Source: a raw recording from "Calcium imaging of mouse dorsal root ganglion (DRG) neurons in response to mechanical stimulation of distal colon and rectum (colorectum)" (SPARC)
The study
The authors keep mouse DRGs (T12 to S1) connected to the colorectum ex vivo, in 32–34°C Krebs solution, and image neurons during distension, mucosal shear and chemical stimulation, to characterize colorectal afferents and map their positions.

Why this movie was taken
One of many recordings surveying ganglia; not selected, so it may be uneventful. L2 DRG, male, 8.8 weeks, saline group. The file name indicates mucosal shear (fluid flow along the colorectal lining; 20–30 ml/min in the record); "lyr2" probably means a second focal layer. VGLUT2 sensory neurons express GCaMP6f (brighter when calcium rises); widefield. Only a small share of the neurons serve the colon. Top: fluorescence as deposited, reduced in size. Bottom: same field, aligned, rise over baseline relative to surroundings (black none, white 4%), lightly smoothed in space and time; it hides field-wide changes, and focus shifts, movement or debris can light it up; rings or crescents are probably dust. 180 frames, one in 17 of 3051 kept, so brief events can be missed. No time stamps (complete recordings of this series last about 30–35 s); stimulus onset and scale not recorded.

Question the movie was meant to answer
Do any neurons in this ganglion change calcium during mucosal shear, and if so which, when and for how long?

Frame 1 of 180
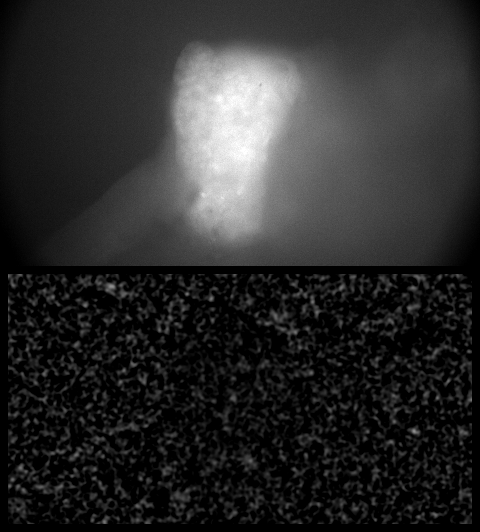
The L2 dorsal root ganglion is a packed cluster of sensory cell bodies, still wired through its nerve to the colorectum. Each neuron sends one axon branch to the periphery and another toward the spinal cord. When flow shears the colonic lining, mechanically gated channels in sensitive endings can depolarize them; spikes travel up the axon, and if they invade the soma, voltage-gated calcium channels open and GCaMP6f brightens. From GCaMP imaging in general, a brief burst should give a fast rise and a decay over about a second, and sustained firing a plateau. The experiment asks which somata, if any, do this during shear; since few L2 neurons serve the colon, one or a handful would be a plausible yield.

At this moment the ganglion appears to be at rest. Its wedge-shaped body glows with resting GCaMP fluorescence, mottled by rounded somata, a few brighter than their neighbours, which may reflect more indicator, higher resting calcium or better focus rather than activity. A dim strand leaving its lower flank is probably a nerve or root. In the rise-over-baseline map, the ganglion carries only faint grain like that of the empty surroundings, so no neuron shows a convincing calcium rise. Whether shear has begun is unknown.

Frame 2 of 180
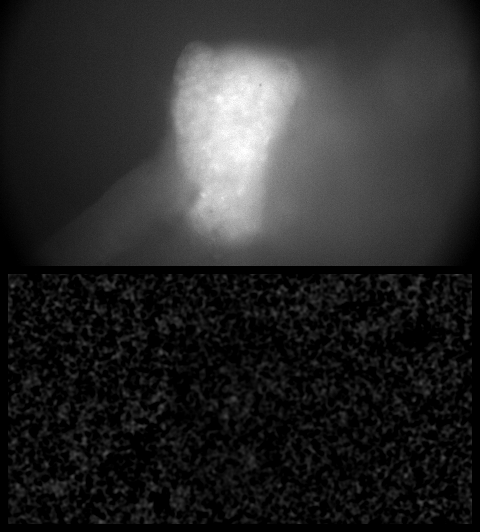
The ganglion's neurons stay at rest over this interval, with no soma showing a calcium rise that would indicate a volley of spikes arriving from the colon. The resting GCaMP6f pattern is unchanged, and the rise-over-baseline map is, if anything, quieter. A couple of faint patches in mid-ganglion recur at about the same place, but they are no stronger than the grain outside the tissue, and smoothing in time could carry noise from one frame to the next.

If the recording lasts the usual 30–35 s, these frames are roughly 0.2 s apart. A GCaMP6f transient from a burst would probably outlast that gap, so a strong response beginning here should have left a glowing soma. A single spike in a deep or defocused neuron could still go unseen. The quiet fits either a baseline before flow or shear that has not recruited these cells; the frames cannot separate the two.

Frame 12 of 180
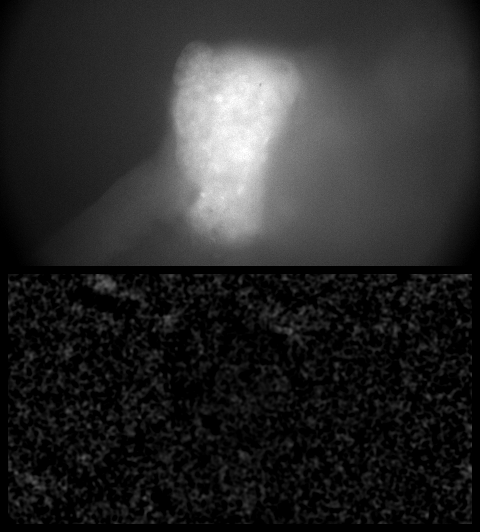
The ganglion's neurons show no new firing through roughly the first two seconds, if the recording has the usual length: no soma develops a compact calcium rise that builds and decays. One of the faint mid-ganglion patches noted earlier stays in the same place and sinks slowly, by nearly half between frames 1 and 12. Steady fading in a fixed, cell-sized spot is not how random grain behaves, so one soma may have begun with slightly raised calcium and be clearing it over seconds. It is too faint to call activity.

The map's clearest new signal lies outside the ganglion, where no cell bodies are visible: a patch with a dark companion strengthens gradually beyond the upper end. That pairing suggests something drifting or shifting, not GCaMP6f reporting spikes. Weaker patches now also lie along the ganglion's two upper margins. They straddle the tissue edge and are no brighter than the off-tissue one, so slight movement or refocusing of the preparation is likelier than active neurons there. Flow starting in the attached colon could tug on the tissue, but so could bath perfusion; this is no evidence of stimulus onset. A later rise confined to one rounded soma would be more persuasive.

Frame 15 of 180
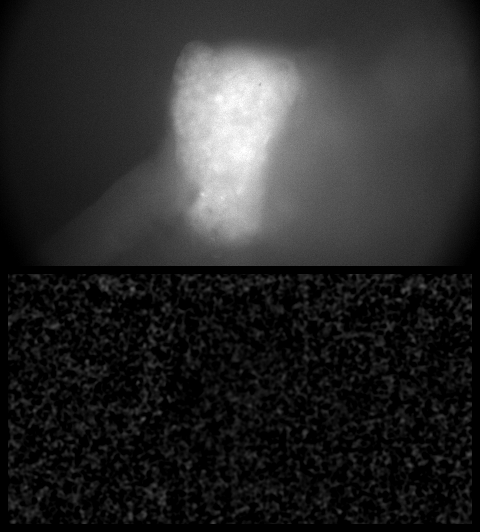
The ganglion's neurons stay quiet, and what subsides over this half-second or so (assuming the usual recording length) is probably a small mechanical disturbance rather than a calcium response. The faint patches on the two upper margins of the ganglion are lost within the first frame or two, and the stronger off-tissue patch with its dark companion fades more gradually, leaving only a trace. Another weak patch, far from the cell bodies on the side of the nerve-like strand, also fades. Fading alone would not exclude GCaMP6f, whose signal also falls within such a time as calcium is cleared, but changes in places without somata point to tissue or fluid shifting and settling back.

Within the ganglion, no rounded soma keeps a signal above the grain, so there is still no sign of a colonic afferent firing strongly. The settling does not reveal whether flow has started.

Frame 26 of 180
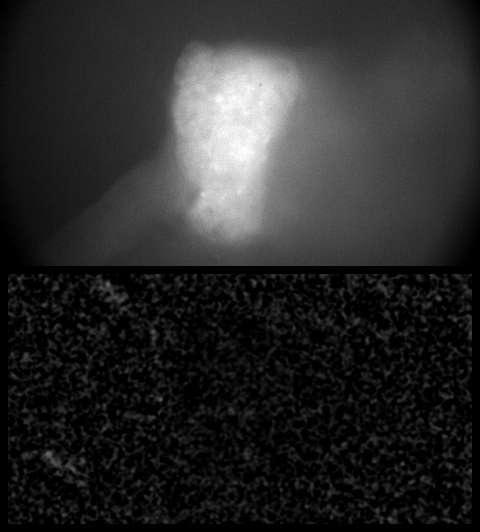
One neuron in mid-ganglion may have briefly fired. A compact, roughly soma-sized rise appears between frames 21 and 22, is weaker but in the same place at frame 24, and is lost by frame 26. If the recording has the usual length, that is onset within about 0.2 s and decay within less than a second, the shape expected when one spike or a short burst invades the soma, calcium channels open and calcium is then cleared. It is the first signal here to sit among cell bodies and behave this way, but it is faint, so it is only a candidate. A single transient cannot show that the cell serves the colon or that shear drove it; spontaneous firing would look the same.

The off-tissue patches return at frames 17 and 26, but are weak or absent when this spot appears, so that movement probably did not cause it. Their return corrects my picture of one disturbance settling: it recurs, perhaps with perfusion.

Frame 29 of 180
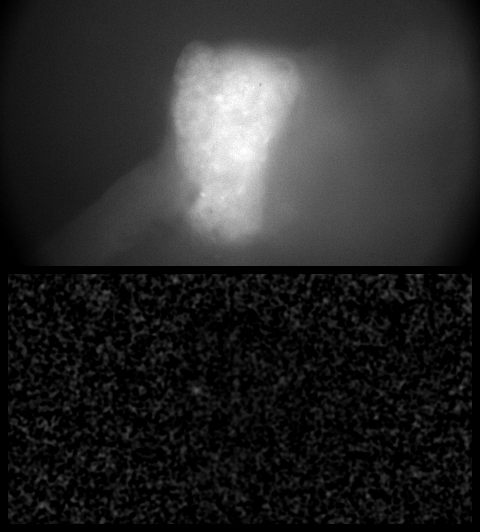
A second neuron-sized calcium signal may be starting, this time in a soma just inside the flank from which the nerve-like strand leaves. Nothing stands out there at frames 26 and 27, a faint spot appears at frame 28, and it is brighter and compact in the same place at frame 29. That is a rise over about 0.2–0.4 s if the recording has the usual length. Spikes invading one cell body and opening its calcium channels could produce this, and smoothing in time may make the onset look slower than it was.

The off-tissue patches fade as the spot grows, so it does not simply follow that disturbance, and the somata stay equally sharp through these frames, so a focus change is an unlikely cause. Persistence, or a smooth decay in the same soma, would strengthen the case for firing. With stimulus timing unknown, colonic shear and spontaneous firing remain equally possible sources.

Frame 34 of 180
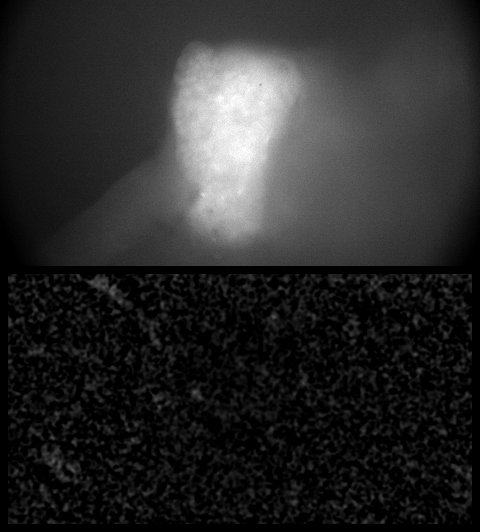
The neuron just inside the flank near the nerve-like strand has probably fired and its calcium stays up: its signal is at nearly the same level in every frame from 29 to 34. If the recording has the usual length, it rises within about 0.4 s and has then held for about a second without clearing. That is long for a single spike, so continued low-rate firing or unusually slow calcium clearance in this cell is likelier. The rise stays small, well under 4%, as could happen with few spikes or a defocused soma.

A second signal joins it from frame 30 less than one soma-width farther along the flank, is strongest at 31–32 and fading by 34. Because the first spot does not move or weaken as this one comes and goes, a neighbouring cell body or a process probably fired briefly, rather than one signal spreading. The off-tissue patches strengthen only as the second spot weakens, so that disturbance explains neither. The flank cell is now a better candidate than the central one, though one isolated response cannot distinguish colonic shear from spontaneous firing.

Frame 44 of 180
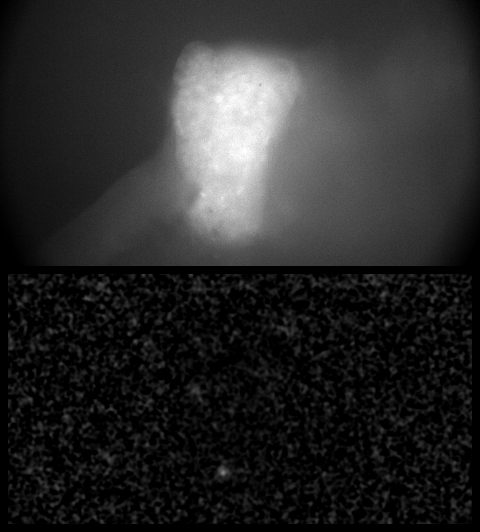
Three neurons now appear to fire within about two seconds. The first is the central soma that flashed briefly around frame 22: in the same place, its calcium signal returns at frame 36, is bright and compact by 37–39 and fades through 41–42. If the recording has the usual length, that is a little over a second, as a short spike train followed by calcium clearance would give. A second response by the same cell makes real firing much likelier.

As it fades, a soma in the lower-middle of the ganglion gives a small, compact signal at 41–43, nearly gone by 44, and a soma in the narrow lower end brightens from about 41 and is strongest at 43–44. The flank cell stays faintly raised throughout.

The off-tissue disturbance is weak while the central cell peaks, but returns at 41–43 with the two lower signals, so movement could contribute to those. Its earlier returns lit neither place, which favours calcium. Onsets roughly a second apart are probably too far for axonal conduction delay alone. Flow reaching different receptive fields, different thresholds or independent spontaneous firing could each produce them.

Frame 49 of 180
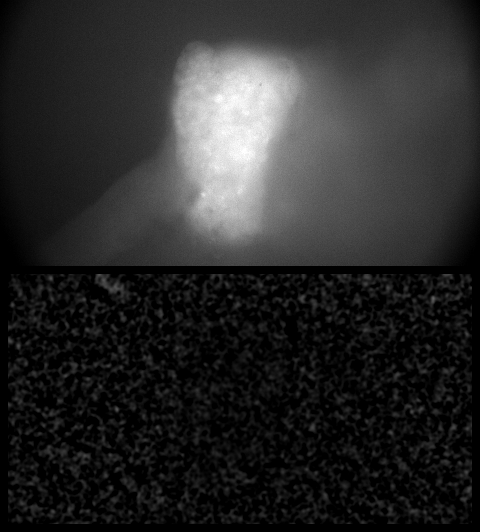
The neurons that had been signalling return toward rest. The soma in the narrow lower end, strong at frame 44, is weaker at 45, dimmer still at 46 and nearly lost by 47. If the recording has the usual length, its calcium signal lasted about a second and cleared in roughly half a second, so it probably stopped firing around frame 44, and pumps and buffers then brought calcium down.

The neuron near the nerve-like strand behaves differently: its small signal holds through 47 and only then starts to sag, still a little above its starting level at 49. It has thus been raised for about 4 s since frame 28. The lower cell's quick fade shows that GCaMP6f can report faster clearance here, which favours continued sparse firing in the flank cell, though slower clearance in that cell or a focus change remains possible.

By frames 48–49 no soma stands out clearly, while the off-tissue disturbance returns, again without lighting a new soma. With stimulus timing unknown, this quiet cannot be read as shear ending.

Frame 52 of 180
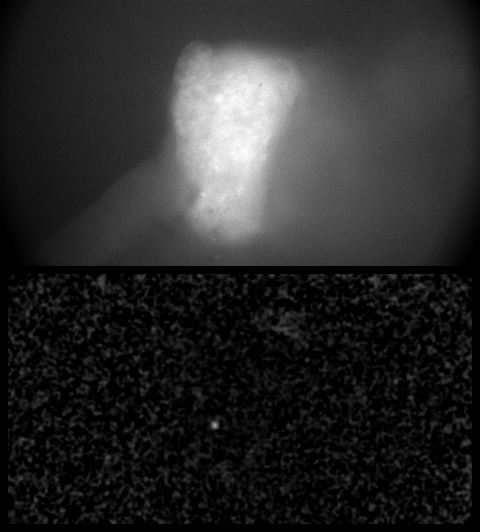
The lower-middle neuron, set in from the flank that bears the nerve-like strand, fires again and more strongly. In the same soma that gave a small signal around frame 42, calcium is at baseline at frame 49, begins to rise at 50, and is bright and compact at 51 and 52. If the recording has the usual length, most of that rise takes about 0.2 s, fast enough for one or a few spikes invading the soma and opening its calcium channels. A second response from exactly the same place also makes the earlier faint one more believable as firing.

The mechanical disturbance overlaps this onset: patches beyond the ganglion's upper end and near the strand are clear at 50–51. The one near the strand is gone by 52 and the upper one is weaker, while the soma stays bright, with no dark companion, which favours calcium over movement. A broad, faint patch at the opposite upper margin spans many cells across the tissue edge, so shift or refocus is likelier there.

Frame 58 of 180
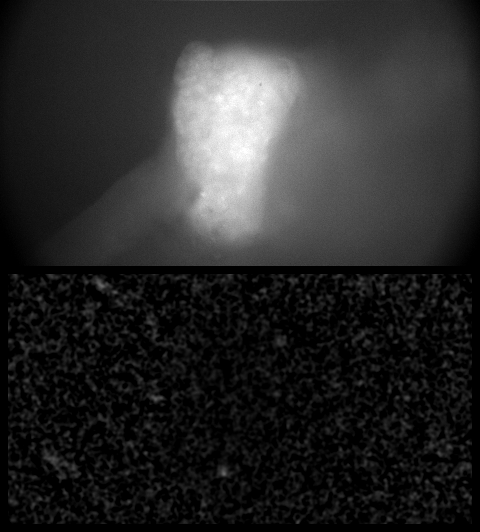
The lower-middle neuron stops firing and clears its calcium, so its response looks like one short burst or even a single spike. Its soma dims at frame 53, is faint at 54 and is lost by about 56–57. If the recording has the usual length, the whole transient lasted about a second. The fall is slower than the rise, as expected when calcium enters quickly through voltage-gated channels and is then buffered and pumped out.

As it fades, the soma in the narrow lower end may fire weakly: a faint spot appears there at 53–54, sinks at 55–56, and returns brighter and compact at 58. It lies exactly where the cell responded around frame 44, so that cell may be firing repeatedly. A weaker spot near the strand-side flank, also at 53–54, is the flank cell, still slightly raised.

The mechanical disturbance rebuilds from 56, with patches beyond the upper end and near the strand by 58, so movement could contribute to the lower-end spot. Whether it persists as they fade will help decide.

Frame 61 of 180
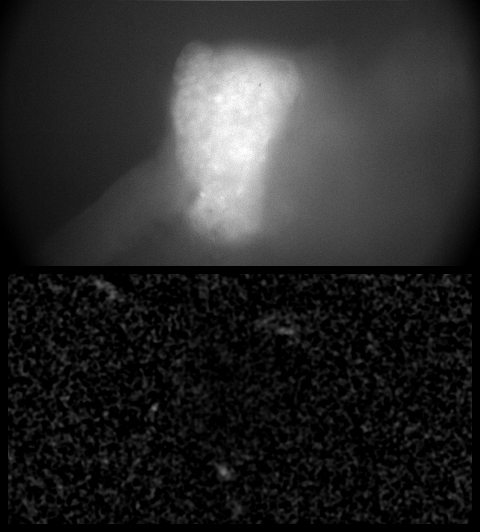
The neuron in the narrow lower end of the ganglion is probably firing in a sustained way. Its calcium signal, compact but weak at frame 58, strengthens through 59–60 and still holds in the same soma at 61. If the recording has the usual length, it has stayed up for about 0.6 s, longer than the earlier weak flicker there, so several spikes are probably adding calcium faster than it is cleared. It sits exactly where the response around frame 44 did, so this cell probably fires in repeated bursts.

The mechanical disturbance argues both ways. The patch near the strand peaks at 59 and is gone by 61 while the soma stays bright, and the lower end of the ganglion moves sideways only at 61, after the soma had brightened, which favours calcium. The patch beyond the upper end persists, however, so some movement cannot be excluded.

A broad streak also grows along the upper margin opposite the strand, spanning several cells, so tissue shift or refocus remains likelier than firing there. A small spot at 61 lies just outside the strand-side edge, where no somata are visible, so I would not count it.

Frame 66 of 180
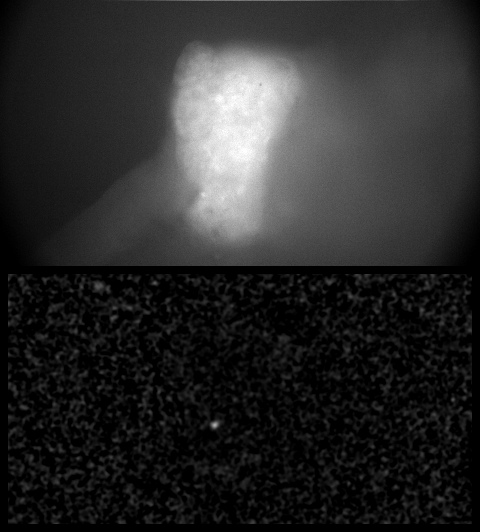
The lower-middle neuron, set in from the strand-side flank, fires a fresh burst. Its soma is near baseline at frame 64, bright and compact at 65, and still bright at 66. If the recording has the usual length, the rise takes about 0.2 s or less, as expected when spikes invade the soma and open its calcium channels. The site is the same as at frames 41–43 and 51–52, so this is its third response, roughly 2.5 s after the second. Disturbance elsewhere is now weak, limited to a small patch beyond the upper end, so movement explains this onset poorly.

The lower-end signal spreads and fades through 62–63 and is nearly lost by 64, consistent with calcium clearance after firing stops. However, the ganglion shifts slightly sideways at 61–62, and the upper-margin streak and the spot outside the tissue fade alongside the lower-end signal, so movement may have shaped its later part. Repeated bursts would fit either shear-driven or spontaneous firing.

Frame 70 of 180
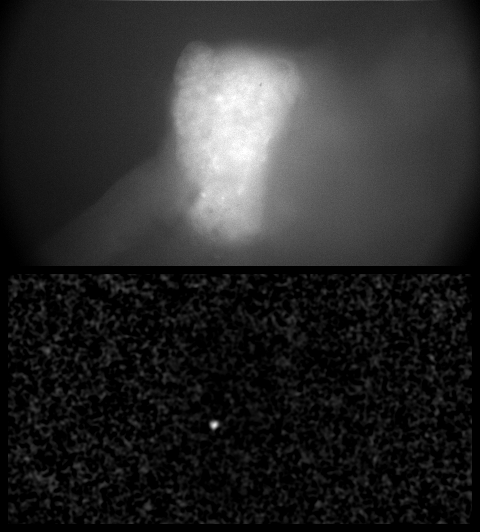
The lower-middle neuron fires again before its calcium has fully cleared, giving its highest calcium level so far. Its soma dims from frame 66 through 67 to a weak but visible spot at 68, then is brightest at 70. In the unsmoothed fluorescence the jump falls between frames 69 and 70, so the partial recovery at 69 is probably temporal smoothing, and the rise took about 0.2 s or less if the recording has the usual length. The jump is about the same size as the one at frame 65, close to 4% relative to the surrounding tissue. The higher peak therefore needs no stronger burst: a similar calcium load simply landed on what pumps and buffers had not yet removed.

The spot stays compact and in place, while the patch beyond the ganglion's upper end fades by 68 and stays weak as the soma brightens, so movement is a poor explanation. A faint patch near the opposite upper margin at 67–68 is too diffuse and brief to count as firing.

This is now the most convincing active neuron in the movie. Repeated firing could reflect a maintained or pulsing stimulus at its endings, but intrinsic spontaneous firing would look alike, and nothing here identifies it as a colonic afferent.

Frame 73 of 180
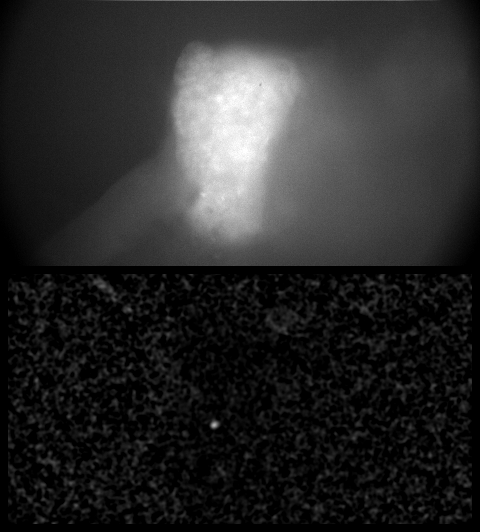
The lower-middle neuron passes its peak and clears calcium after its latest burst. Its soma stays near peak at frame 71, dims at 72 and further at 73, while keeping its compact shape and place. If the recording has the usual length, it loses about a third of its signal in roughly 0.4 s. That is about the same fraction as after the burst at frame 65, so pumps and buffers appear to be removing calcium at a similar pace; the soma is still bright at 73 mainly because it started from a higher level. No further spikes are needed to explain this fall.

The patch beyond the ganglion's upper end returns from 71, again with a dark companion, and a broad, faint patch appears at the upper corner opposite the strand by 73. Both probably reflect movement or refocusing. Neither matches the soma's time course, since the neuron was already bright before they appeared. No other soma has clearly joined it, so this looks like one cell's firing rather than a shared response.

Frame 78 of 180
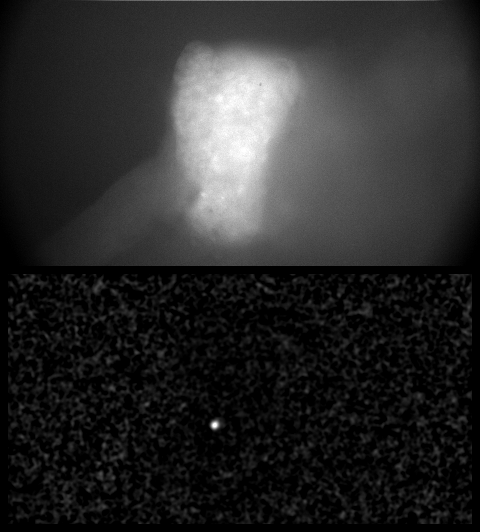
The lower-middle neuron fires another burst before its calcium has returned to baseline. Its soma keeps dimming to a weak spot at frame 75, jumps at 77 and approaches the top of the 4% scale at 78; the slight recovery at 76 is probably temporal smoothing. If the recording has the usual length, the rise takes about 0.2–0.4 s. New spikes are reopening calcium channels while pumps and buffers are still clearing the previous load. The jump, about 4% relative to the surroundings, is close to those at frames 65 and 70, so each event probably carries a similar number of spikes, perhaps very few, and the record height comes from adding to residual calcium.

Movement explains this poorly: the patches beyond the upper end and at the upper corner fade by 75–76, and only the first returns, weakly, as the soma brightens. Onsets at frames 65, 70 and 77 are unevenly spaced, so they show no obvious fixed rhythm.

The soma in the narrow lower end shows a faint signal at 75–76 that sinks by 77, perhaps a few spikes, though the ganglion also shifts very slightly sideways then. The bursting neuron could be following shear or firing spontaneously.

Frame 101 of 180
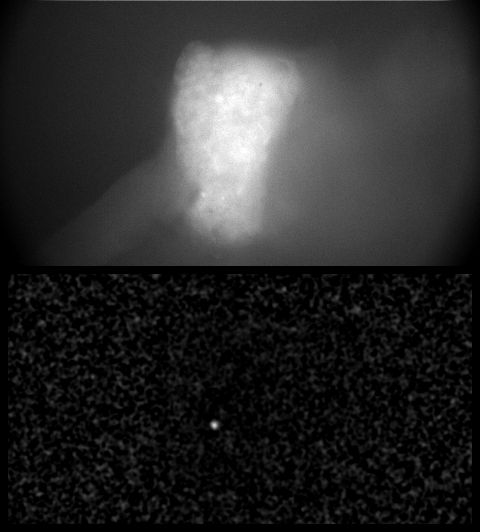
The lower-middle neuron falls silent, slowly returns to baseline and then fires again. Its soma declines smoothly from near the top of the scale at frame 78 to a weak spot at 82 and a trace at 86–88, and is at baseline by about 90. If the recording has the usual length, nearly 3 s pass without a detectable new burst, with calcium still falling for about the first 2 s, long enough for pumps and buffers to clear the load.

Firing resumes at frame 94, where the same soma jumps from baseline within about 0.2 s by an amount close to the earlier events. A second jump follows at 97–98, about 0.7 s later, and lifts calcium to the top of the scale before it falls to a moderate level at 101. The cell thus produces similar-sized events at varying intervals, and closely spaced ones add together.

No off-tissue patch accompanies the onset at 94, which further weakens movement as a cause. Faint lower-end spots at 81–82 and 87–88 coincide roughly with tiny sideways shifts of the ganglion, so they are poor evidence of firing. No other soma joins in, so a pulsing or renewed shear stimulus remains no better supported than spontaneous firing.

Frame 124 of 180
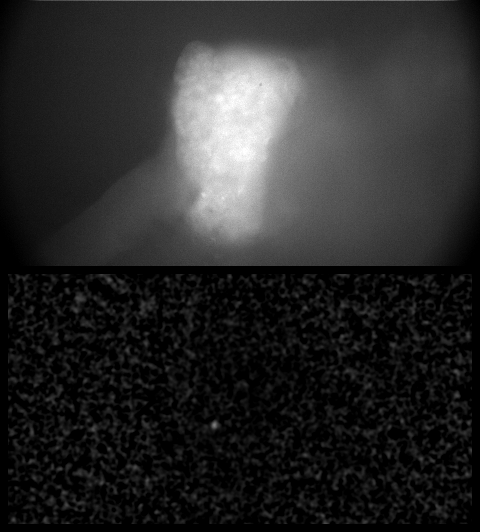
The lower-middle neuron fires twice more, with nearly complete clearance between. Its calcium jumps again to the top of the 4% scale at frames 103–104, about a second after the previous event, so calcium must have been added faster than it was removed. It then declines smoothly, is dim by 109, a trace at 113 and close to baseline by 118. If the recording has the usual length, it decays by about two-thirds each second, typical of GCaMP6f reporting calcium cleared after firing stops.

At 120 the soma jumps once more, in about 0.2 s, peaks at 120–121 and is weaker by 124. This response looks smaller, but its jump is about the same size as the one at 103, close to 4%. It peaks lower because almost no calcium was left to add to, so there is no sign here of fewer spikes, adaptation or rundown.

No comparable off-tissue disturbance accompanies either rise. The flank cell shows only a faint signal around 106–112, too weak to call. The spacing of this neuron's events, rather than their strength, seems to set its calcium level, but without stimulus timing that spacing cannot be assigned to shear or to spontaneous firing.

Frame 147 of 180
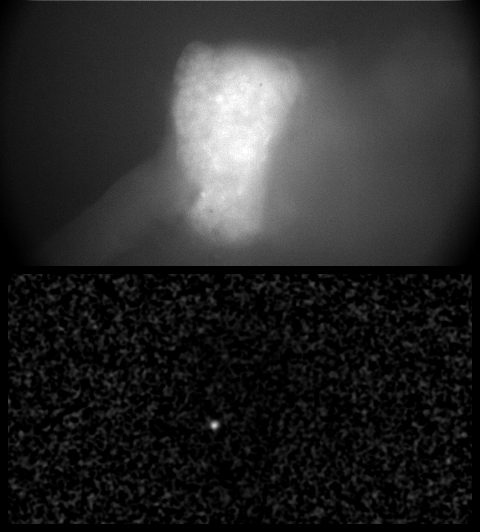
The lower-middle neuron finishes clearing calcium, rests, then fires again. Its soma is only a trace by frame 128, fades to baseline by about 133–135 and stays there to 145, then reappears faintly at 146 and is round and compact in the same place at 147. If the recording has the usual length, it has been about 4–5 s since its last event, the longest observed gap since the bursting began, with calcium at baseline for roughly the last 2 s, although a weak, brief event between views could be missed. The new rise takes about 0.2–0.4 s, as expected when spikes invade the soma and open its calcium channels.

At 147 the response has reached about the size of the one at 120 and is still climbing, so there is no rundown so far, and no proof yet of a stronger burst.

No other soma or off-tissue patch brightens with it, so movement is an unlikely cause. Onsets at 94, 120 and 146 are evenly spaced, roughly 4–5 s apart, so slow colonic movements or pulsing flow could be driving it, but extra events fell between the first two and intrinsic bursting remains equally possible.

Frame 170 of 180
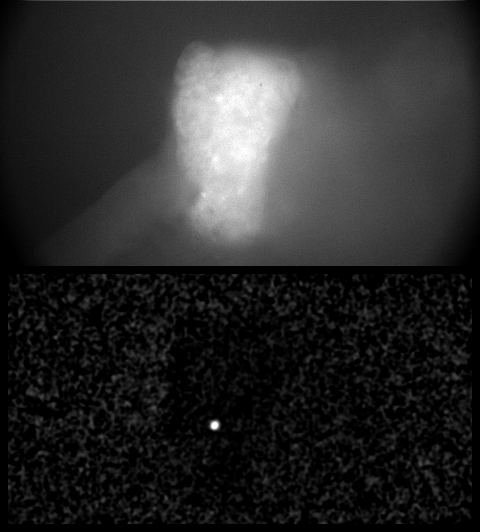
The lower-middle neuron now fires often enough that its calcium no longer clears. The rise begun at frame 146 continues to about 149 and totals more than one and a half times any earlier jump, so several events probably came in quick succession. The soma is at or near the top of the 4% scale in almost every view to 170. If the recording has the usual length, that is over 4 s without a return to baseline, whereas after its peak at 103–104 this cell had dimmed greatly within about a second.

The map's scale is saturated, but the plain fluorescence shows that the plateau is uneven: calcium sags around 151–152 and 160, falls to about half its peak by 167–169, and jumps back at 153, 161 and 170. The fall before 170 has the pace of earlier clearances and the rebound the size of earlier jumps. This looks like the same kind of event recurring at intervals of roughly one to two seconds or less, rather than a new mode of steady discharge. A brief off-tissue patch at 168 comes after the fall began, so movement does not explain it.

No other cell clearly joins in. Maintained shear could drive such firing, but with stimulus timing unknown, so could a spontaneous increase in excitability.

